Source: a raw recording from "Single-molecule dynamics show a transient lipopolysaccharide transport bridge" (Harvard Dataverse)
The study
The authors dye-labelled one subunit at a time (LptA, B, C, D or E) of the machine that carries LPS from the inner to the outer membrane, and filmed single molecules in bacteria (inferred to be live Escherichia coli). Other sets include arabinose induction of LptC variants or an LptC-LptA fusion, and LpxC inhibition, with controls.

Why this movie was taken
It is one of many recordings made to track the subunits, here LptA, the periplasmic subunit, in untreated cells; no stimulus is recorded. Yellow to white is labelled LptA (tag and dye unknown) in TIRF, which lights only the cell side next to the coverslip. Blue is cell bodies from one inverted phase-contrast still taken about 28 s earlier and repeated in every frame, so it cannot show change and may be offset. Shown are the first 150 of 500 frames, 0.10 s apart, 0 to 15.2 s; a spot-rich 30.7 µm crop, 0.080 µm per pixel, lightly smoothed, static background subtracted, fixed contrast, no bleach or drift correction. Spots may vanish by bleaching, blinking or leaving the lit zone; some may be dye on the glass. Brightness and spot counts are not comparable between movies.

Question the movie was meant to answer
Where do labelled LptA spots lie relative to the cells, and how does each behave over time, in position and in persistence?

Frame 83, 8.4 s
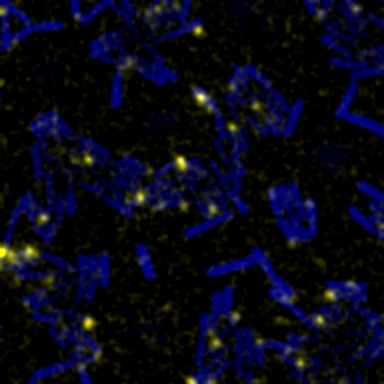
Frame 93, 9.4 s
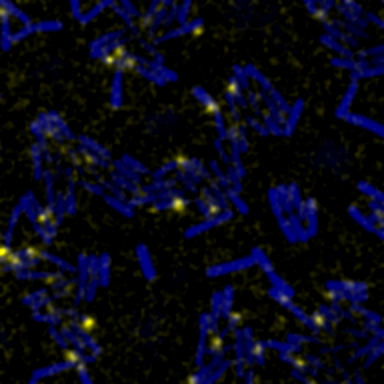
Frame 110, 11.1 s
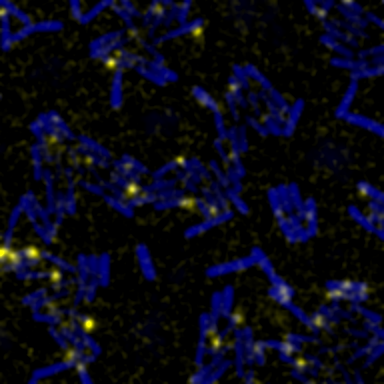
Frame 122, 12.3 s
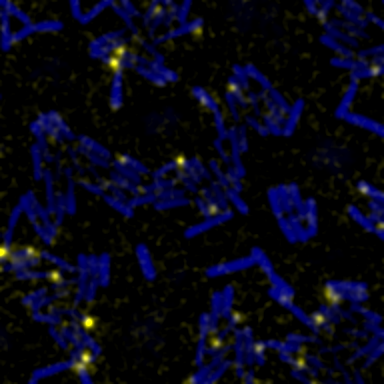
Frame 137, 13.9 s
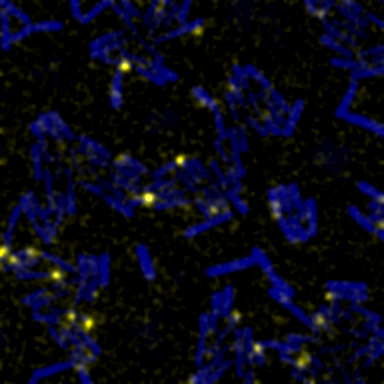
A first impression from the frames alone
The separate stops here may be one slowly wandering LptA followed for about 7 s. Seen: a focus near the jutting cell's base at 8.2 s lies progressively to one side at 8.7, 9.1, 9.4 and 9.9 s. It then lies progressively back the other way at 10.8, 11.6 and 12.3 s, and passes its start by 13.9 to 15.2 s, a range of roughly 1.8 µm. The notes treat this as a drift, a hold and a creep. Placed in order, the positions form a nearly continuous path with only small reversals near 8.4 and 13.0 s. Known: free periplasmic protein should cross this range within a frame or a few, and a rigid two-membrane bridge should not cover it. Inference: this could be an intermediate state, such as LptA held by a mobile inner-membrane partner or by a bridge that diffuses slowly as a unit. Several blinking molecules at neighbouring sites could imitate it.

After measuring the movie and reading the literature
One LPS-bridge protein creeps along one cell
In one bacterium, a glowing spot of LptA, part of the bridge that carries lipopolysaccharide to the outer membrane, can be followed creeping about 1 micrometre for nearly 4 seconds and then pausing, but the later motion that would make it a 7-second journey contains jumps too large for that same slow spot.

LptA is the soluble link in the bridge that carries lipopolysaccharide to the outer membrane. The first reader saw scattered stops near a jutting cell as one slowly wandering LptA followed for 7 s, perhaps an intermediate state.

The 7 s path fails its own test. At the slow speed measured earlier, the moves at frames 134-136 (0.81 um) and 137-138 (0.39 um) are very improbable. A second bright spot is resolved about 0.5 um away at frames 123-125, and separated spots are lit together at 138 and 147-150. The link across dark frame 84 is also uncertain.

What stands is shorter: one track in one cell. From frame 85 to 121 a spot is fitted in 37 of 37 frames, covers 1.0 um along one cell, and steps 0.075 um at the median against 0.327 um when frames are shuffled. Fixed foci did not shift with it. Background noise is almost uncorrelated from frame to frame, so temporal averaging did not make the path. Spatial smoothing and saturation can hide a close neighbour. The crop was chosen as spot-rich and this event was picked by eye, so no frequency follows.

It moves at about 0.065 um2/s in frames 85-105 and 0.005 in 106-121. The first value lies in the mobile range (above 0.03) of 45 of 77 LptC, 13 of 31 LptB and 2 of 18 LptD tracks, one movie each. LptA riding on the inner-membrane complex is therefore the simplest reading, at about 55%, but the partner is inferred. Speed cannot decide alone, because two LptD tracks also move. Among LptA tracks only 6 of 60, 4 of 93 and 2 of 30 are this mobile, and shuffled frames give 2.8, 2.6 and 0. A clear second LptA case appears in one of two other LptA movies.

The pause could be docking. It is within the spread of fixed foci but looser than their median, still creeps, and simulated walkers pause like this by chance in 3-52% of runs. The same site was lit at frames 18-32 and again at 147-150, so a second molecule may have taken over.

The source title already states a transient bridge; the paper was not openable, so whether it plots such tracks is unverified. The nearest paper I opened tracks TonB and FepA, both more tightly confined. The searches returned no other live-cell LptA tracking. This is one good example of a slow LptA, with little new. Simultaneous imaging of LptA and LptC would settle the partner.

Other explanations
(a) Several LptA molecules in the same cell, mobile or fixed, exchanging the lead in f122-150: about 90%. Jumps at f134-138 and resolved pairs support it.
(b) The hold is a second, fixed molecule taking over at f104-107: about 35%. For: 0.46 um shift (P=0.046); the hold site was lit at f18-32 and again at f147-150 while another spot sat at about (130,67). Against: intermediate positions at f105-106.
(c) The drift itself is fixed sites trading brightness: about 10%. The spot takes a continuous series of positions. The shuffle test alone cannot exclude slow exchange: the (331,295) track also passes it but looks like fixed neighbours in the kymograph.
(d) A whole bridge diffusing: about 12%; 2 of 18 LptD tracks move.
(e) LptA or dye on some other membrane component: about 20%; no label control was available.
(f) Stage motion: under 3%. Cell motion cannot be tested, as the cell image is one still; other spots in the group staying near their sites argue against it.
(g) A real stop versus chance: at D=0.05 simulated walkers give a window this tight in 3% (two-dimensional) to 52% (one-dimensional) of runs. Undecided.
The probabilities are judgements and overlap.

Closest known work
Nearest by topic, not openable: PMC10842706, the source; same data, transient bridge in the title.
Nearest that I opened: PMC5147803 (passages), single-molecule tracking of TonB and FepA in live E. coli. Same: inner- and outer-membrane proteins followed one by one. Differs: other proteins, and confinement within about 0.27 and 0.18 um radius, against a 1.0 um path here. Left as new: one example of a slow LptA path with a pause, and not a new principle.
PMC11458178 (passages): LptC connects LptF-LptG with LptA; no cell tracking in passages read. PMC12498426 (passages): bridge jelly-roll interactions described as transient; in vitro. PMC12738788, PMC10794137 and PMC9972910 (opened for keywords): nothing on tracking matched. PMC13742822 (opened, 1,786 characters; abstract): structure of LptH docked on LptB2FGC, no mobility. PMC5575297 (abstract only): LptC-LptA complex.

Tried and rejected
Repeated frames: none. Temporal averaging in the file: background noise has frame-to-frame correlation of at most 0.03, so processing did not create continuity. First fixed-focus fits had wrong coordinates, redone. Greedy drift estimate at long lags mixed in the wrong spot; replaced by a check. Directed transport: sign-flip p=0.039, lag-1 correlation -0.25, path included a 0.62 um step over dark frames; not claimed. Intensity as a one-emitter test: weak, since fixed foci differ about two-fold and bright spots saturate. The tracker's crowding score is insensitive (0.02 for f78-134, although fits resolve pairs), so "6 of 6 strict" in a check does not prove 6 single molecules. Earlier statement that the path is one molecule at 35% to f138 and 15% to f150: lowered after a check. Not runnable: two-colour partner test, label control, bleach-step test on raw counts, the remaining 350 frames.

